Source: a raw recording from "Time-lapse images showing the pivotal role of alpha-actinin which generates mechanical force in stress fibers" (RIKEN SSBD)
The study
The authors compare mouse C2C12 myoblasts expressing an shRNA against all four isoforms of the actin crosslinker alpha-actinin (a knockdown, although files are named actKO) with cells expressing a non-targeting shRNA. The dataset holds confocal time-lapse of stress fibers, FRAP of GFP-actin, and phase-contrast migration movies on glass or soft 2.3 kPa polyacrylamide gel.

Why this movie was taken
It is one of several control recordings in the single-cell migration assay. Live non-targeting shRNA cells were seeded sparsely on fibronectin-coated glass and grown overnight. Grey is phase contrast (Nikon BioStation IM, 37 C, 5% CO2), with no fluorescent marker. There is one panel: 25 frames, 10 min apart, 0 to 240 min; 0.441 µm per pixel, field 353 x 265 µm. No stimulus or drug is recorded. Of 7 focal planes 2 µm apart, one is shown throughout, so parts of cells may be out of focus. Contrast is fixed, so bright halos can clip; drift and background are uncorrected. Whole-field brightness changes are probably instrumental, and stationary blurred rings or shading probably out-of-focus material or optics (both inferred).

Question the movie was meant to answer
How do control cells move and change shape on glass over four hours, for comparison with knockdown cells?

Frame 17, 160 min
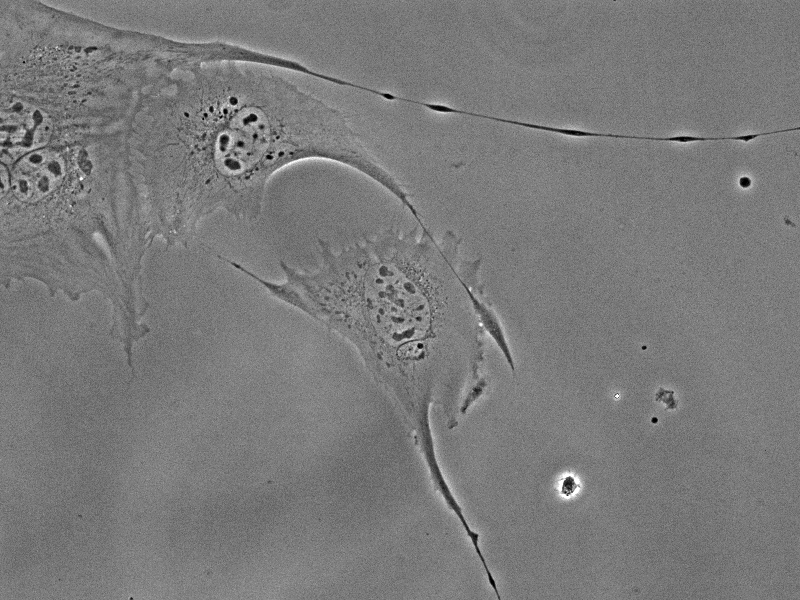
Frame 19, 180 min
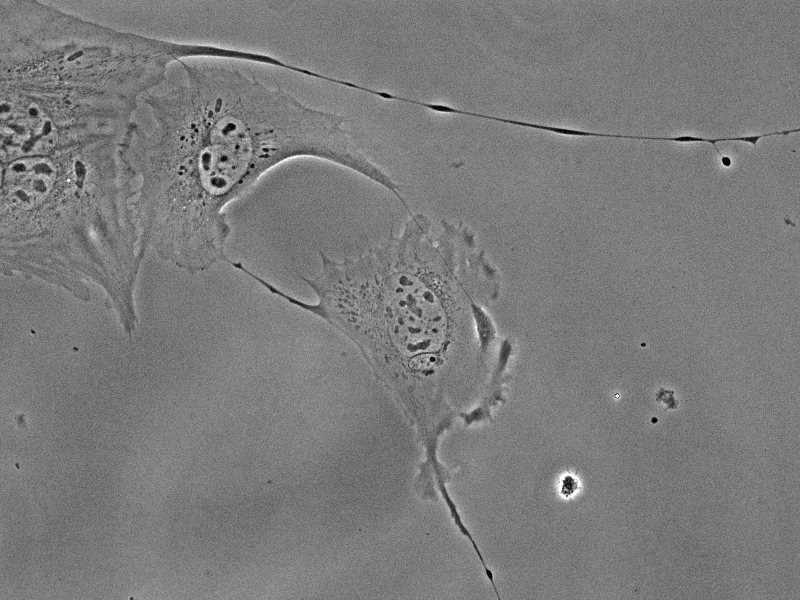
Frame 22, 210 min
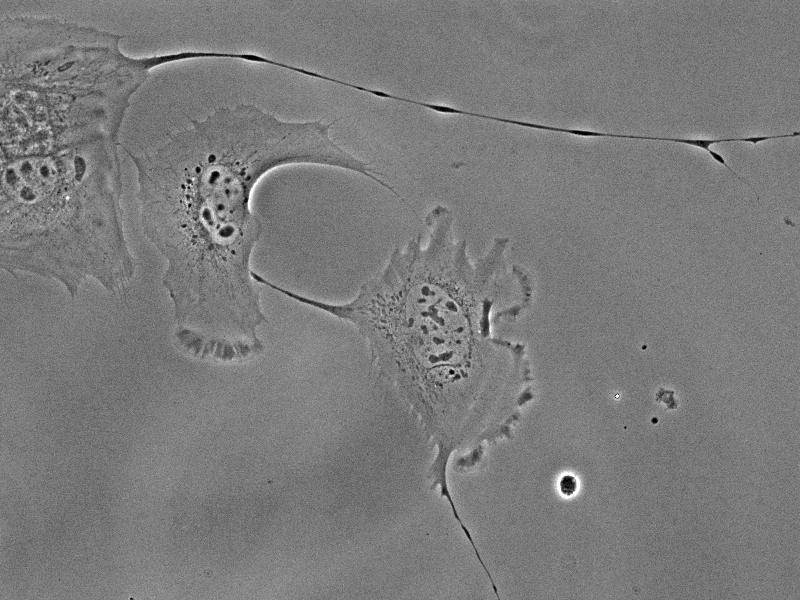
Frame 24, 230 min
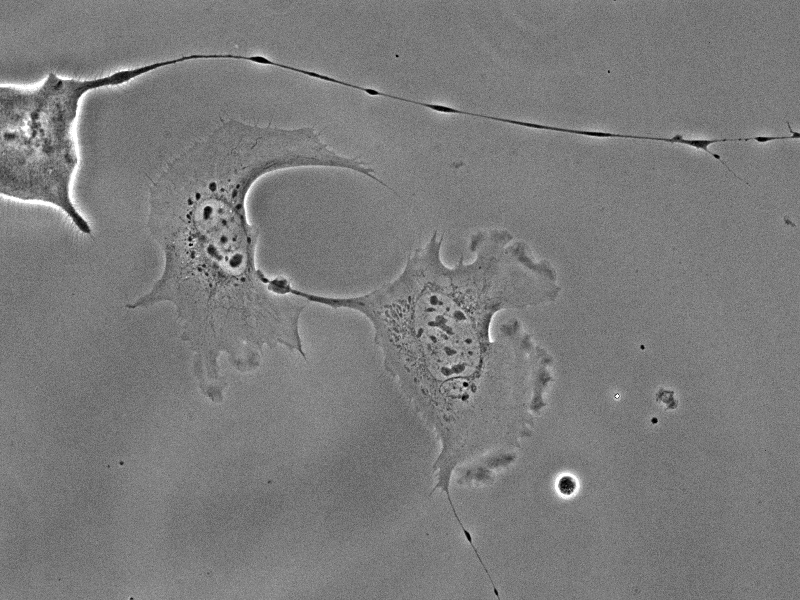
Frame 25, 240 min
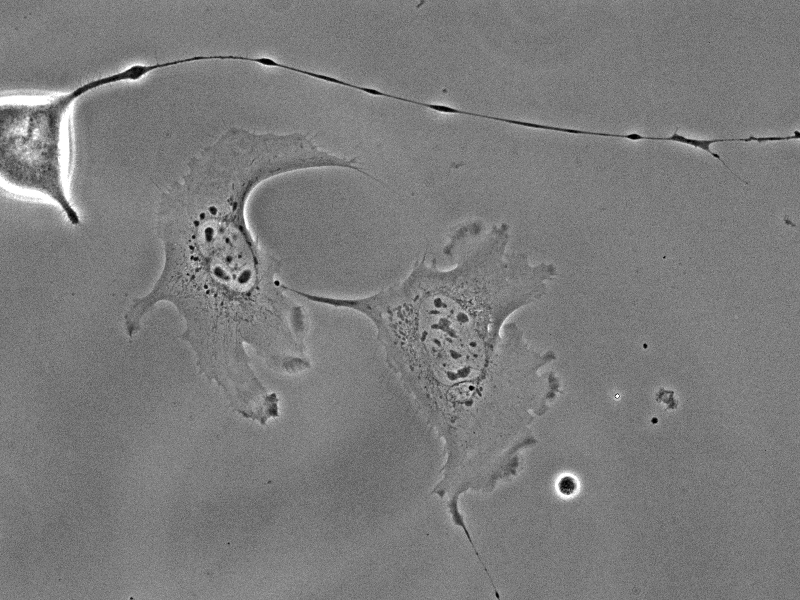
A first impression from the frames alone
A multinucleate cell rounds within about 20 min while keeping a long process and a corner spike. Seen: the cell is spread at 210 min, fringed with retraction fibres at 220 min and compact with a phase-bright rim at 230–240 min. A long process and a dense lower spike remain, with a concave edge between them. Known: mitotic cells commonly keep some adhesions, and fused myotubes are normally postmitotic. Inference: probable mitosis of a cell made multinucleate by failed division, with retained anchors that could bias spindle orientation or respreading. Stress or detachment remains possible.

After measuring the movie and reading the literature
Multinucleate muscle precursor probably enters mitosis, nuclei slightly staggered
In one mouse myoblast with at least three nuclei, the two nuclei still in view lost their nucleoli one after the other, and the body then quickly pulled in while a very long thin process stayed in place, so the cell was most likely entering division, although the movie ends before any division is seen.

What is missing comes first: this is one cell in one of six movies, it is half out of frame, and recording stops before any metaphase plate, anaphase or daughter appears. The dataset cannot supply those tests.

The large cell at the upper left holds at least three closely packed nuclei and trails a thin beaded process for about 300 um to the right edge. The rounding is real. In the part in view, hand-drawn area falls from 5473 to 962 um2 between 210 and 240 min, with retraction fibres at 220 min and a bright halo from 230 min. Area was already shrinking slowly, by 16%, from 190 to 210 min. Background is steady and the metadata give one focal plane throughout, so projection, averaging or a plane switch cannot have produced it; cropping does make the area partial, and 10 min sampling limits any ordering to one frame.

The process keeps its position: its midline between 340 and 600 px holds within one pixel and one bead stays put. It is not inert, however. Dark signal in its distal part drops 17% while the proximal part gains, another bead steps inward at 210-220 min, and a swelling appears near the base, so some material probably moves toward the body. A short lower spike also remains.

The main evidence for mitosis is nuclear and was not in the first note. The upper nucleus loses its dark nucleoli between 190 and 210 min, coarse contrast falling from 15.5 to 10.1, and looks filled with fine threads. The adjacent nucleus stays at 14.3-14.7, then drops to 7.4 at 220 min, when neither outline is visible. Neighbouring cells keep their nucleoli. Against a simple reading, the upper box regains contrast at 220 min, possibly as dark chromatin clumps, and the texture numbers do not prove threads. Loss of nucleoli, loss of outline and rounding is the established phase-contrast sequence of mitotic entry, so I infer mitosis at about 85%. Stress, detachment and death remain possible; a round cell in another control never divided.

Origin of the extra nuclei by failed division, and any effect of the anchors on spindle or respreading, are untested.

No other cell entering rounding was seen in five further movies. The likely source paper could not be read. Persistent protrusions in mitosis (PMC7619237), retraction-fibre memory (PMC7614879) and asynchronous mitosis in multinucleate cells (PMC6721583) are in print. What is left is one combined example. The idea that the slower nucleus sets the timing of rounding is weak, since shrinkage had begun before it changed.

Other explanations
1) Stress contraction or detachment (about 8%). For: interphase rounding also makes retraction fibres (PMC10165398, abstract); slow area loss before 210 min. Against: one nucleus loses its nucleoli while the cell is still spread and the adjacent nucleus is unchanged; neighbours unaffected.
2) Cell death (about 5%). For: the round cell in another control ends swollen and granular; outcome here unknown. Against: no blebs or shrunken dense nuclei in view.
3) Focus or imaging artefact for the whole event (about 2%). Against: single plane, steady background, the adjacent nucleus sharp at 210 min.
Separate questions: the stagger alone could come from the upper nucleus moving out of plane (about 15-20%); it was crisp at 160-190 min, which argues against it. Origin as a fused myotube is unlikely by broad, motile shape and growth conditions but untested.

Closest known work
Nearest, opened in passages: PMC7619237, isomorphic division, where elongated endothelial and mesenchymal-like cells keep pre-mitotic shape and protrusions through mitosis, while endothelial cells in 2D culture round up. Same: a long process persists. Differs: here the body contracts strongly, the cell is multinucleate and no outcome is seen.
PMC7614879 (opened, passages): retraction fibres tie mitotic cells to the substrate and guide respreading. Differs: thin fibres in MCF10A, not a thick beaded process.
PMC6721583 (opened, passages): asynchronous mitosis and premature condensation in fused CHO and micronucleated cells. Same: nuclei of one cytoplasm at different stages. Differs: induced and chromosome preparations, not live and spontaneous.
Abstracts only: PMC3763371, PMC10165398, PMC4872764, PMC9106588, PMC4471912.
Left as new: only the combination in a single spontaneous C2C12 cell.

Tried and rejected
Process tracing beyond x=600 px (jumped to a side branch). Cell-2 nucleus boxes (off target) and its late window counts. Fine/coarse texture ratio as proof of threads (not specific). My first claim that the process shows no redistribution, withdrawn because its distal signal falls 17%. Whole-frame drift, exposure and plane switching as causes (metadata). First plotting attempt failed on a module. Two searches for multinucleate C2C12 mitosis found no close case.

